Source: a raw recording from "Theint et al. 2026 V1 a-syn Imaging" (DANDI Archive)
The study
Lewy body dementias involve alpha-synuclein aggregates in cortical neurons and impaired visual perception. Thy1-jRGECO1a mice were injected in primary visual cortex (V1) with alpha-synuclein pre-formed fibrils, which seed aggregates, or a control solution, then imaged awake through a cranial window over the following months, at rest and during drifting gratings.

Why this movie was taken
It is one of many recordings collected to compare neuronal activity between treatments and over time. Mouse 967, awake and head-fixed, faces a black screen 6 months after injection; the file does not say which injection it had. No stimulus is given. The field is upper-layer V1. jRGECO1a, a red calcium indicator, brightens in neurons and their processes when they fire; aggregates are not reported. Left: fluorescence at fixed contrast. Right: the same field as dF/F against each pixel's 30th percentile, black 0% to white +67%, smoothed; faint flickering grain is photon noise. Imaged at 10 Hz, 4 raw frames averaged, so 0.4 s per frame; 150 frames, 0 to 59.6 s, an excerpt (raw frames 901-1500 of 3000). Pixels 1.1 µm. Rigidly aligned; motion in depth and bleaching uncorrected. Brief events are blurred by averaging.

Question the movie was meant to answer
What spontaneous activity do neurons in this field show, where and when?

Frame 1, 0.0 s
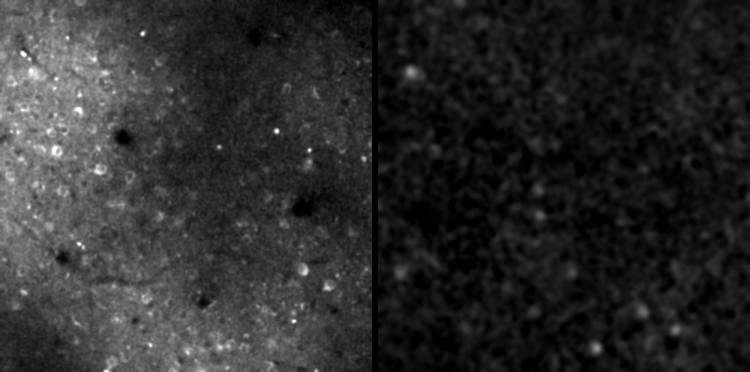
Upper-layer V1 is mostly quiet as the excerpt opens, with only a handful of neurons above their own baseline. The clearest raised spots in dF/F are one cell body in the densely labelled tissue on one flank and three scattered near the opposite edge. The close-up adds a few weaker, isolated ones. Most other neurons and the neuropil sit near baseline, so no population-wide event is under way. With one frame I cannot tell whether these cells are starting to fire or decaying from earlier spikes.

The labelled cells are probably mainly layer 2/3 pyramidal neurons. Many look like rings because jRGECO1a fills the cytoplasm and largely spares the nucleus; the haze between them is dendrites and axons. The round dark gaps are probably blood vessels, and the broad dim band probably lies under a surface vessel. Small, steady bright puncta may be indicator trapped in lysosomes, known for jRGECO1a, and cannot be read as synuclein aggregates.

Spikes open voltage-gated calcium channels, and the indicator brightens, then fades over hundreds of milliseconds. Without visual drive, firing reflects recurrent cortical, thalamic and arousal-related input. The recording asks whether that activity stays sparse or becomes synchronous; the injection is unknown, so no treatment effect can be inferred.

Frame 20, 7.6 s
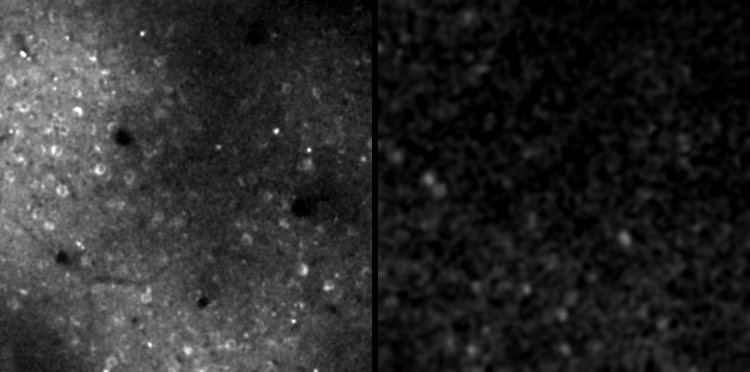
Firing stays sparse and passes between individual neurons rather than recruiting the population. After brief flashes in single cells at 0.4 and 0.8 s, the strongest event comes at about 1.2 s: one neuron on the sparsely labelled flank reaches the top of the dF/F scale and thin processes beside it rise too. These are probably its dendrites, with calcium entering as spikes spread back into them, so a short burst is likelier than a single spike. By 2.4 s that cell is near baseline while a different neuron nearby is active. The first cell peaks again at 4.4 and 6.0 s, at more than half its first amplitude, so it fires repeatedly.

At 7.2 s several cells along the lower edge flash together. Now two adjacent somata on the densely labelled flank and one isolated cell opposite are modestly raised, which one coincidence cannot tie to shared input. The flank cell bright at 0.0 s has returned to baseline.

The neuropil, a blur of axons and dendrites, falls about 10% across the field within one frame at 6.0 s and recovers in the next. Rings stay sharp and the steady puncta keep their brightness, so a dip in shared neuropil calcium is likelier than depth motion. Neuropil signals in V1 are known to be coherent over at least 200 µm (PMC5519560).

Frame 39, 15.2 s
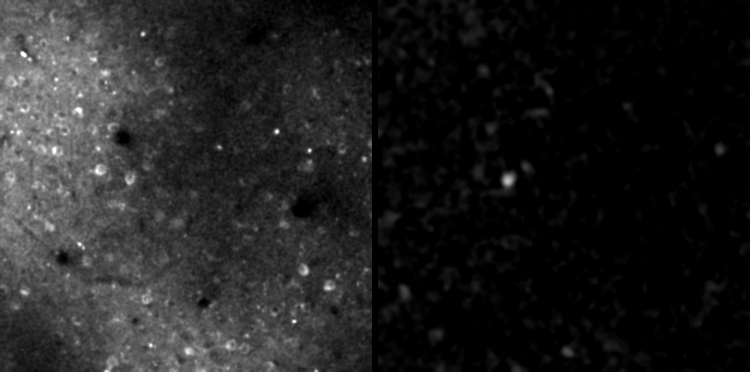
Spontaneous firing continues as a turnover of small sets of neurons, some of which fire again and again. At 8.0 s one of the two dense-tissue neighbours of 7.6 s peaks. At 8.4 s the sparse-flank neuron that led at 1.2 s returns to the top of the dF/F scale, is down to half by 8.8 s, and has faded by 10.0 s, when several other cells are weakly active. At 11.2 s a cell at that flank's outer edge is bright. One dense-tissue neuron stays raised from 10.8 to 12.0 s and another, nearer the midline of the field, from 11.6 to 12.8 s; both outlast a single brief transient, so they probably fire several times.

At the inner margin of the dense tissue, near a vessel, one neuron bursts to the top of the scale at 14.4 s and fades. Now its immediate neighbour has risen strongly, its ring brightening in fluorescence too, probably from a short burst.

The neuropil is raised around 10–11 s, drops about 10% for a single frame at 12.8 s and rebounds above baseline. Rings are as sharp as ever at 12.8 s and the steady puncta hardly change, so this is more likely a dip in shared neuropil calcium than depth motion. It does not show that every cell falls silent: one soma is still visible through it.

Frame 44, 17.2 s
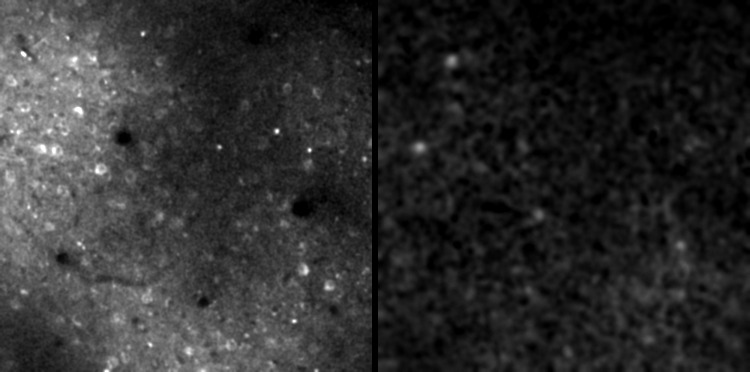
Neurons around the inner margin of the dense tissue take turns being active, each for under about a second at a time. The cell strong at 15.2 s has faded to a faint trace by 15.6 s, when its immediate neighbour fires again, about a second after its own burst at 14.4 s; that neighbour is weak by 16.0 s. A third cell nearby rises at 16.4 s and a fourth, weakly, by 16.8 s, still visible now. Shared local input could link them, but independent spiking would look similar. The first cell's drop within one 0.4 s frame is ordinary for this indicator: jRGECO1a in V1 of Thy1 mice has a half-decay of roughly 0.11–0.18 s, measured under anaesthesia (PMC6181368).

Elsewhere, three neighbouring cells near the field edge are modestly raised together at 16.0 s, one of them already active at 15.2 s. Now two neurons within the dense tissue brighten, in fluorescence as well as dF/F, which favours real calcium entry.

The neuropil rises and falls within fractions of a second and not equally everywhere. The rings stay sharp through these swings, so changing shared input to the neuropil is likelier than depth motion.

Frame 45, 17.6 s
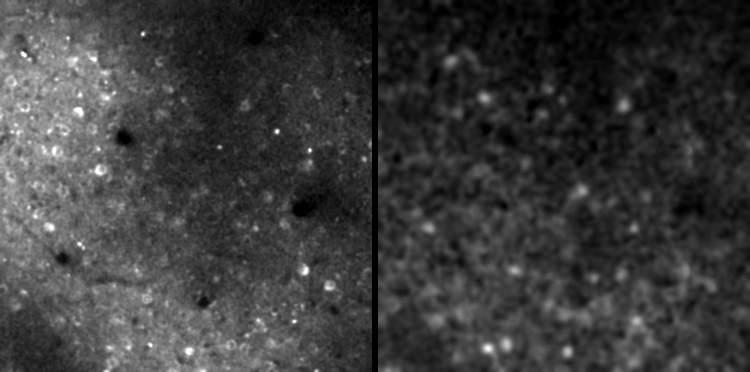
More neurons are raised together than at any earlier point described, and the neuropil rises with them, so this is probably a moment of loosely shared input rather than a shift of the imaged depth. About a dozen separate somata, scattered over both flanks and the middle of the field, are above baseline, most of them not prominent 0.4 s ago. The strongest are two adjacent cells near the field edge, with a third close by whose body also brightens in fluorescence. The neuropil is now about 10% above its usual level, most strongly across the lower half. Arousal-related or recurrent input could lift cells and neuropil together, but nothing here reports arousal.

The thin vessel segment keeps its contrast and the steady puncta keep their brightness, so neither a large depth shift nor a change in detection explains the rise. The rings are only slightly less sharp than usual, so a small movement could still inflate the weakest cells.

Of the two dense-tissue neurons bright at 17.2 s, one has returned to baseline and the other is still raised. A fall that quick is possible for jRGECO1a after a short transient, so both still fit real calcium entry. Whether the newly raised cells fade on separate schedules should show how far they act independently.

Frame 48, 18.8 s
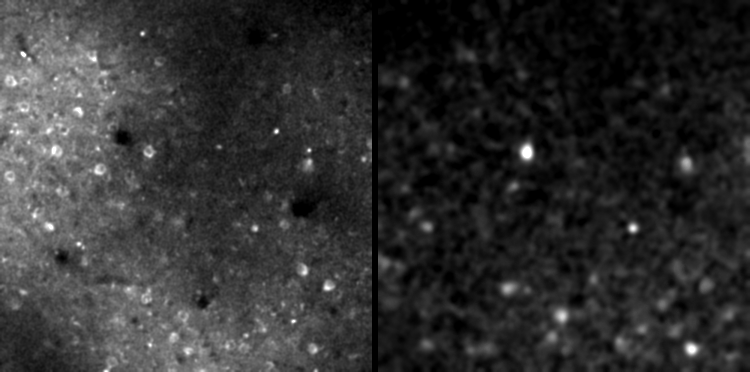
The raised group keeps its size but concentrates into a few strongly active neurons, and these look like real calcium transients. A neuron beside the vessel at the dense tissue's inner margin goes from near baseline at 18.0 s to the top of the dF/F scale at 18.4 s and stays there now, its ring newly distinct in fluorescence. A cell near the far corner rises at 18.0 s, peaks at 18.4 s and is already fading. An isolated neuron strengthens by 18.0 s and stays bright, while one in the dense tissue peaks at 18.0–18.4 s and declines. They hold or fade on their own schedules although the neuropil falls sharply by 18.8 s, so depth motion alone is unlikely, even though the image blurs at 18.4 s as if the brain moved. Sustained signal probably reflects bursts or repeated spikes; the staggered peaks suggest loosely timed drive rather than precise synchrony.

The adjacent pair of 17.6 s fades stepwise: one cell is still clearly raised at 18.4 s, the other declines to baseline by then. That gradual, unequal decline supports real firing in the group at 17.6 s. Neuropil calcium peaks with the cells at 17.6–18.4 s, about 10–12% above its usual level, as expected if many axons and dendrites are active together.

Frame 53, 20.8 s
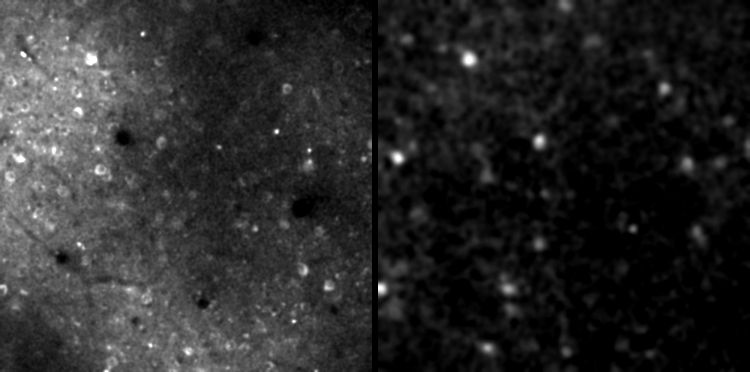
The active set turns over largely within two seconds, and brain movement accounts for part of that. The 18.8 s cells beside the vessel and in the far corner weaken sharply by 19.2 s, roughly as fast as jRGECO1a can decay. At 19.6 s, when the tissue looks smeared as if the mouse moved, the vessel-side neuron rises again together with its neighbour. Both are faint at 20.0 s. Now only the neighbour is bright, and the first cell's ring has gone from fluorescence. The first cell's stepwise decline over almost two seconds, broken by one rise, fits repeated spikes that then stop; the 19.6 s rise is the least certain because of the smear.

A dense-tissue neuron climbs from 20.0 s to a strong signal now, its body brightening too, which favours a burst. Another there is strong from 20.4 s, but vessel streaks newly visible now indicate a changed plane. One neuron near the lower vessel stays moderately raised throughout these shifts, so repeated firing is likelier for it. At 20.4 s about eleven separate cells are raised at once while the neuropil is near its usual level, so this cluster could be shared firing without a field-wide surge, or partly cells entering focus.

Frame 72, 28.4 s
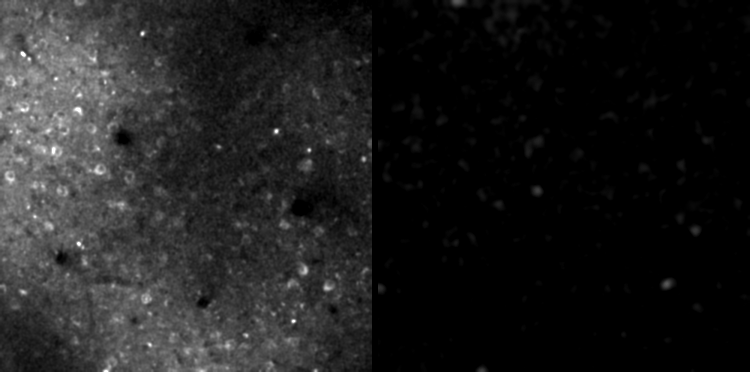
Spontaneous firing thins out but still recurs in a few individual neurons. The vessel-side neighbour that was bright at 20.8 s weakens, then produces the largest event here: it is at the top of the dF/F scale from 23.2 to 24.0 s, peaks at 23.6 s and is near baseline by 24.8 s. That is much longer than jRGECO1a decay after one burst, so it probably spikes for over a second. It fires again, more weakly, at 27.2 s. Another neuron in the upper dense tissue is raised from 23.6 to 24.4 s.

The two strong dense-tissue neurons of 20.8 s are at baseline by 22.0 s. A different one there peaks at 23.2 s with its body bright, and another rises modestly at 26.0 s. Near the lower edge, one neuron is raised at 23.2 and 26.0 s. At 27.2 s the strongest cell is the neuron near the lower vessel that stayed raised around 20 s, so it too fires in repeated bouts.

Now almost every neuron is near baseline, apart from a modest rise in one on the sparsely labelled flank. The neuropil is also low, as it was, more deeply, at 25.2 s. Rings are at their sharpest in both, so quieter neuropil is likelier than a shifted plane, although sparse spiking below detection could continue.

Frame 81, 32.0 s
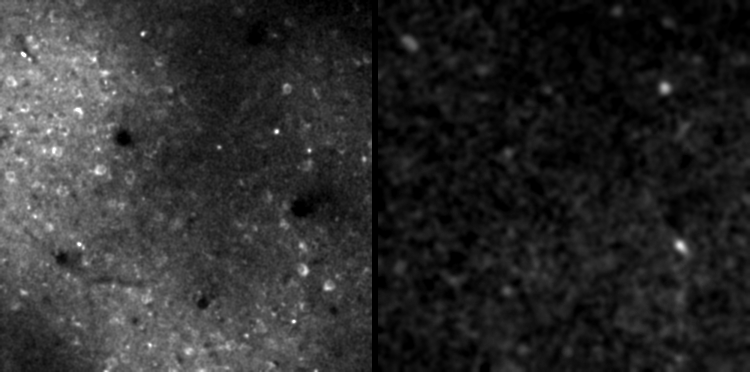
Sparse, alternating firing continues, and it ends with two strongly raised neurons on the sparsely labelled flank. The cell modestly raised there at 28.4 s persists at 28.8 s, is near baseline at 29.6 s and is up again at 30.4 s, which suggests two separate bouts of spiking. At 29.2 s a dense-tissue neuron flashes and is half as bright by 29.6 s, when the active set includes two adjacent somata lower on the sparse flank and one cell closer to the field edge.

At 30.0 and again at 30.8 s nearly every pixel falls below threshold within 0.4 s, with a partial recovery between. Rings stay sharp and the steady puncta hold their brightness while the neuropil is about 12% below its usual level. The tissue has therefore probably not shifted; calcium in many axons and dendrites seems to fall together, and jRGECO1a is fast enough to follow it. Somatic silence is not proven, because somata are mostly near baseline anyway.

Now one neuron near the flank vessel and another farther up reach high dF/F, and both bodies stand out newly in fluorescence, consistent with bursts. The neuropil has recovered with the rings still sharp, so displacement is unlikely to explain these two signals. They may share input, but one coincidence cannot show that.

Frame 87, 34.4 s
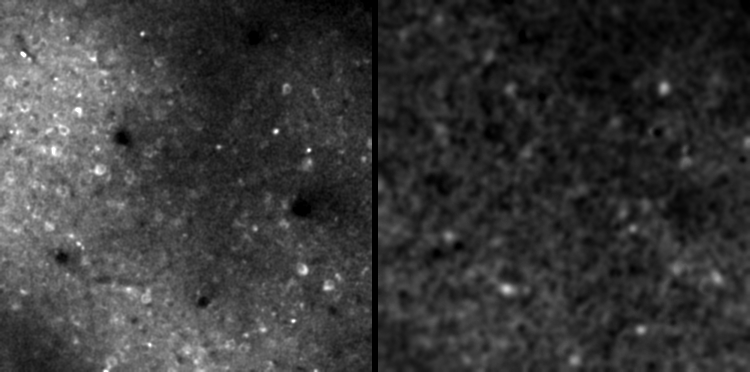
Firing remains sparse and moves between neurons, with several convincing transients. The upper of the two sparse-flank cells bright at 32.0 s fades to near baseline by 32.8 s, climbs from 33.2 s to the top of the scale at 34.0 s, and is now declining. Its ring brightens in fluorescence too. It strengthens at 33.6 s although the neuropil is lower, and fades by 34.4 s although the neuropil stays raised, so a second burst is likely. A neuron by the thin vessel in the lower dense tissue peaks at 34.0 s and is also fading, consistent with a short burst; this near-coincidence does not establish shared drive.

The cell near the flank vessel fades to about a third at 32.4 s, is at least as bright again at 32.8 s and is gone soon after 33.2 s. A loss to a third within one frame is ordinary for jRGECO1a, so two separate bursts less than a second apart are the simplest reading.

The neuropil rises about 9% above its usual level by now, with the rings slightly less sharp, so mild shared input and a little movement may both contribute. A small dense-tissue rise abuts dark spots beside bright puncta, probably sideways displacement rather than firing.

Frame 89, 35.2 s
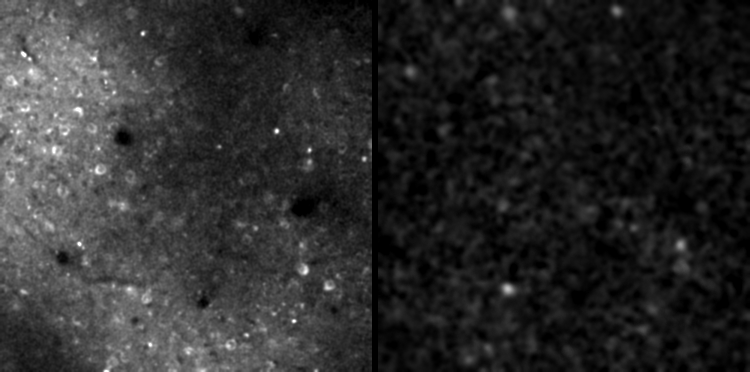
Small, changing sets of neurons stay active, but the plane is moving enough to blur when some of them fire. At 34.8 s one dense-tissue neuron, already outlined as a ring, jumps to high dF/F and its ring brightens in fluorescence, then it is near baseline now. A rise and fall this short suggests a very brief burst, since jRGECO1a can lose more than half its signal in 0.4 s.

Also at 34.8 s, several adjacent somata below the flank vessel rise together. Now one large cell among them has returned to baseline, while the neighbour just above it has become the strongest there, its body also newly distinct in fluorescence. Staggered firing with shared local input is possible, but the flank vessel's changed outline suggests a new depth, so that remains a guess.

The neuron by the thin vessel drops out at 34.8 s and is bright again now. This weakens my 34.4 s reading of a simple fading burst: it probably fired again or left and re-entered focus. The neuropil has eased from its 34.4 s high but is still slightly above its usual level, so there is no sign of a general silence.

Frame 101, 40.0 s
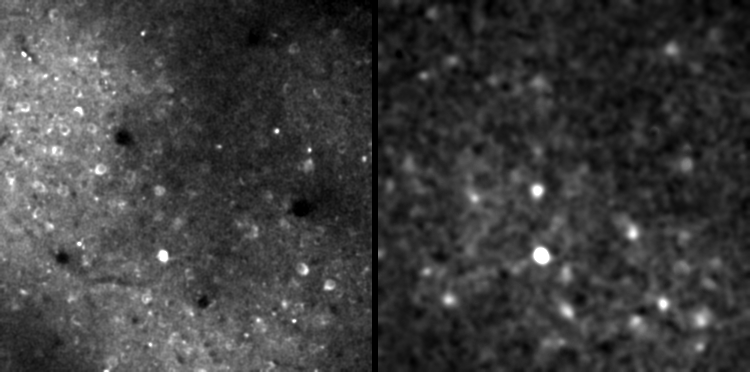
Firing builds from near quiet into the broadest convincing activity so far, led by one strongly active neuron. The neuropil is low at 35.6–36.0 s and lowest at 37.2 s, about 10% below its usual level, while rings stay sharp, so this quiet is probably a real lull in shared activity rather than depth motion. It is not total: one lower-edge cell reaches the top of the scale at 36.4 s and another brightens at 36.8 s.

At 38.4 s a dense-tissue neuron at the field margin reaches the top of the scale, holds through 38.8 s and is weak by 39.2 s, consistent with a short burst, and a far-corner cell flashes. Meanwhile a neuron between the lower vessels climbs from 38.4 s, is near its peak by 39.2 s and stays there now, its whole body glowing in fluorescence. A rise lasting over a second suggests that calcium accumulates during sustained or repeated firing.

Now a second neuron above it is strong, and about ten others are raised, mainly in the lower half; several were already faint at 39.2 s. The neuropil jumps with them, from just below to about 12% above its usual level, and the thin vessel keeps its contrast. Loosely shared input, perhaps arousal-related, is therefore plausible. The rings are slightly less sharp, so movement may still inflate the weaker cells.

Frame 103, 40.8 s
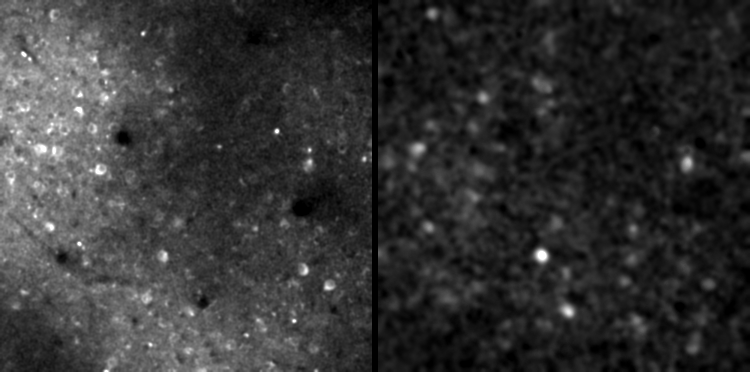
The broad activity changes members and then breaks up within 0.8 s, leaving a few neurons on separate time courses. The lead neuron between the lower vessels steps down through 40.4 s but is still high now, its glowing body dimming in fluorescence. It keeps about two thirds of its peak after 0.8 s, far more than jRGECO1a would hold after spiking stopped, so it is probably still firing at a falling rate. The neuron above it is about half as bright by 40.4 s and gone now, which indicator decay alone can explain. Several of the weaker lower-half cells also fade quickly, as brief spiking would predict.

At 40.4 s new cells join in: two at the dense tissue's inner margin flash, one of them bright in fluorescence too, and both are already weaker. The neuropil stays high at 40.4 s and eases now, so the shared episode lasts roughly a second and different neurons contribute at different moments.

A neuron near the lower vessel stays raised throughout, while one above the flank vessel climbs in both views as the neuropil falls, favouring real calcium entry. Another dense-tissue cell brightens now, but a vessel streak newly visible lower in that tissue suggests a depth shift, so its rise is less certain.

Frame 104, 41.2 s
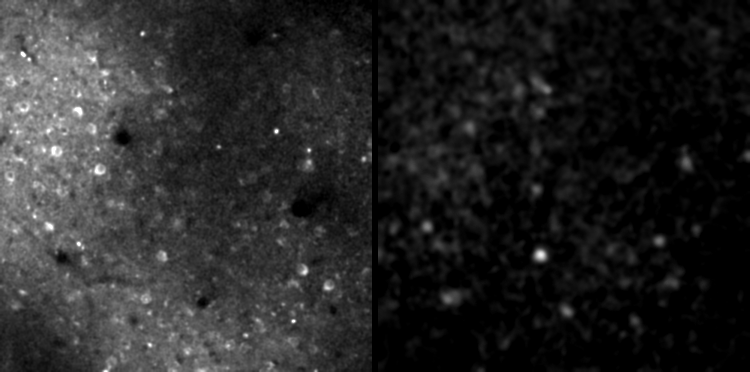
The broad activity of 40.0 s has now reduced to one clearly active neuron and a few fading ones. The lead neuron between the lower vessels is only modestly dimmer than at 40.8 s, although the neuropil falls sharply around it. It still holds more than half its peak over a second after that peak. Decay after a finished burst would have removed nearly all of it by now, so the stepwise decline probably traces continued spiking at a falling rate. The neuron near the lower vessel drops to roughly half to two thirds of its signal, a loss that decay could explain.

The dense-tissue cell that brightened at 40.8 s is gone from both views, and the diagonal vessel streak has faded with it, so its flash was probably at least partly a depth shift. The cell above the flank vessel dims in dF/F, but most of that drop comes from the neuropil around it: relative to its surroundings it loses only about a quarter, so calcium entry there remains the better reading.

Two modest rises appear, one in the lower dense tissue and one below the flank vessel; they could be weak new firing or cells entering focus.

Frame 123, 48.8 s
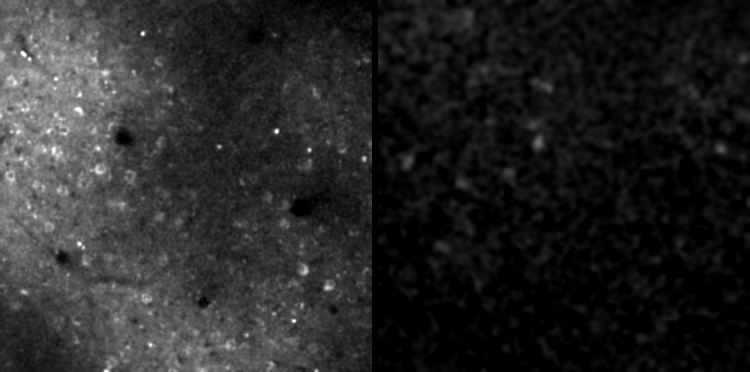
The last strong activity winds down, and spontaneous firing falls to one of the weaker levels of the excerpt. The lead neuron between the lower vessels dims to 41.6 s, rises slightly again by 42.4 s, is weak by 43.2–43.6 s and then reaches baseline. It was elevated for about five seconds from 38.4 s, with a small late rise, so further spikes must have sustained it.

A compact dense-tissue source is strong at 42.4 s, drops out at 43.2 s and returns at 43.6 s, which suggests separate events. The modest lower dense-tissue signal of 41.2 s also recurs to 43.6 s, favouring repeated weak firing over a momentary focus change. A sparse-flank cell near the lower edge is bright at 42.4 s and fading at 42.8 s, and a lower-edge neuron brightens in both views at 46.4 s. The strongest single event of the later part is a neuron at the dense tissue's inner margin, which reaches the top of the scale at 45.2 s as the neuropil around it falls, and is faint by 45.6 s: a short burst.

The neuropil dips repeatedly, about 10–12% below its usual level at 45.6 and 47.2 s, with rings sharp, so shared input is probably low rather than the plane displaced; only 47.6 s is slightly less sharp. Now weak rises reappear, chiefly along the dense tissue's inner margin, with no evidence of synchrony.

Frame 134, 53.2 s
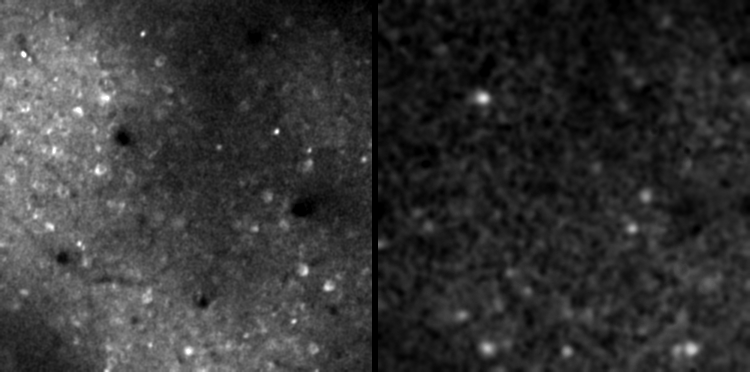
Firing rebuilds from near quiet, and several separated neurons are now strongly raised. At 49.6 s the neuropil drops about 10% below its usual level for one frame while rings stay sharp, so this low is probably a real lull in shared neuropil calcium, though not proof that no cell spikes. At 50.4 s a small group near the lower edge rises, two adjacent rings brightening in fluorescence too. At 50.8 s the neuron that joined the 40.0 s activity just above the lead cell reaches the top of the scale. It is still strong at 51.2 s although the neuropil has fallen around it, and nearly gone by 51.6 s. Its halving and further loss in two steps fit a burst followed by jRGECO1a decay. A neuron near the lower corner is weakly raised over the same period, consistent with a few spikes.

Now a dense-tissue neuron near the vessel dominates and glows in fluorescence, joined by two beside the flank vessel and several along the lower edge. One of these was already raised at 52.4 s. The neuropil rises with them, so loosely shared input is possible. Many dense-tissue rings have blurred and the steady puncta dim slightly, however, so movement probably distorts the weaker cells.

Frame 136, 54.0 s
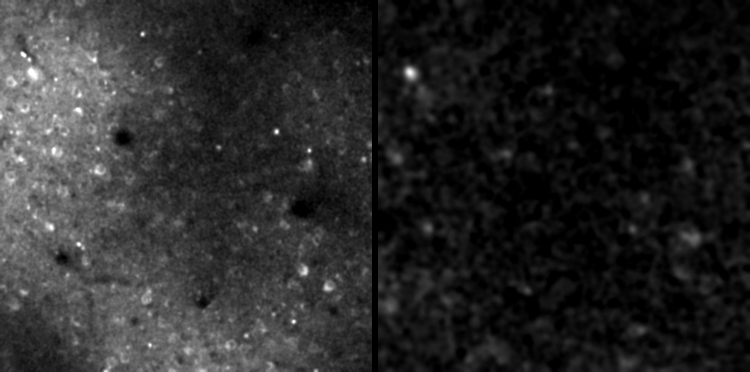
The group raised at 53.2 s breaks up within 0.8 s, and one new neuron in the upper dense tissue takes over. This cell, beside the bright puncta, is moderately raised at 53.6 s and now reaches the top of the dF/F scale, its body glowing in fluorescence. It climbs while the neuropil falls, so calcium entry during a burst is likelier than a depth shift.

The dense-tissue neuron that dominated at 53.2 s is about half as bright by 53.6 s and then gone, and the lower-corner cell fades at a similar rate. That matches jRGECO1a decay after brief spiking, so the breakup needs no depth shift, although dense-tissue rings are sharper again now and movement may have coloured the weaker members of the group. The lower cell of the flank-vessel pair peaks at 53.6 s and fades more gradually, so it probably fired later or longer. A compact source above the lower dense-tissue vessel peaks at 53.6 s and dims, consistent with brief firing.

Below the flank vessel, a soma-sized rise gives way to crescents nearby, which could be weak firing or cells re-entering focus.

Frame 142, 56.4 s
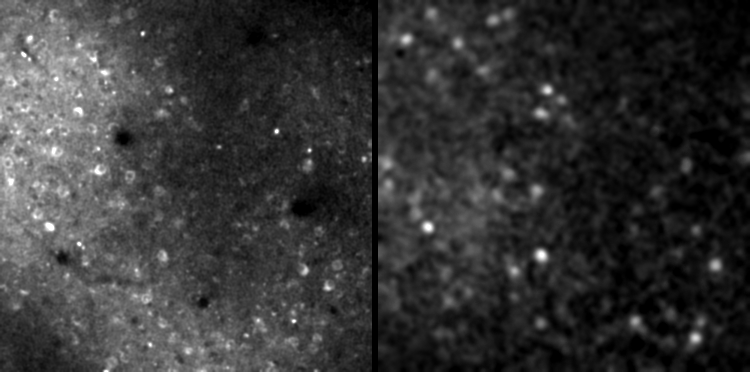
Firing drops to near quiet, then rebuilds in staggered fashion until more than a dozen neurons are raised together. The upper dense-tissue neuron of 54.0 s is weaker by 54.4 s and gone by 54.8 s, about as jRGECO1a should decay, so a burst there remains the simplest reading. The tissue smears strongly at 55.2 s, so the mouse probably moved.

The compact source above the lower dense-tissue vessel, active at 53.6 s, returns at 55.6 s and stays bright in both views until now, which favours repeated firing. The lead neuron of 40.0 s, quiet since about 44 s, climbs again from faint at 55.6 s to the top of the scale, its body newly distinct, consistent with accumulating calcium. The neuron just above it also begins to rise, as it did at 40.0 s, so this pair may share input.

Now several neurons along the dense tissue's inner margin appear at once, and the neuropil rises with them, most strongly in the dense tissue. Shared input accompanying or following the movement, perhaps arousal-related, is plausible. Ring sharpness is only slightly below usual, so a depth shift may contribute to the weaker cells but is unlikely to explain the joint rise on its own.

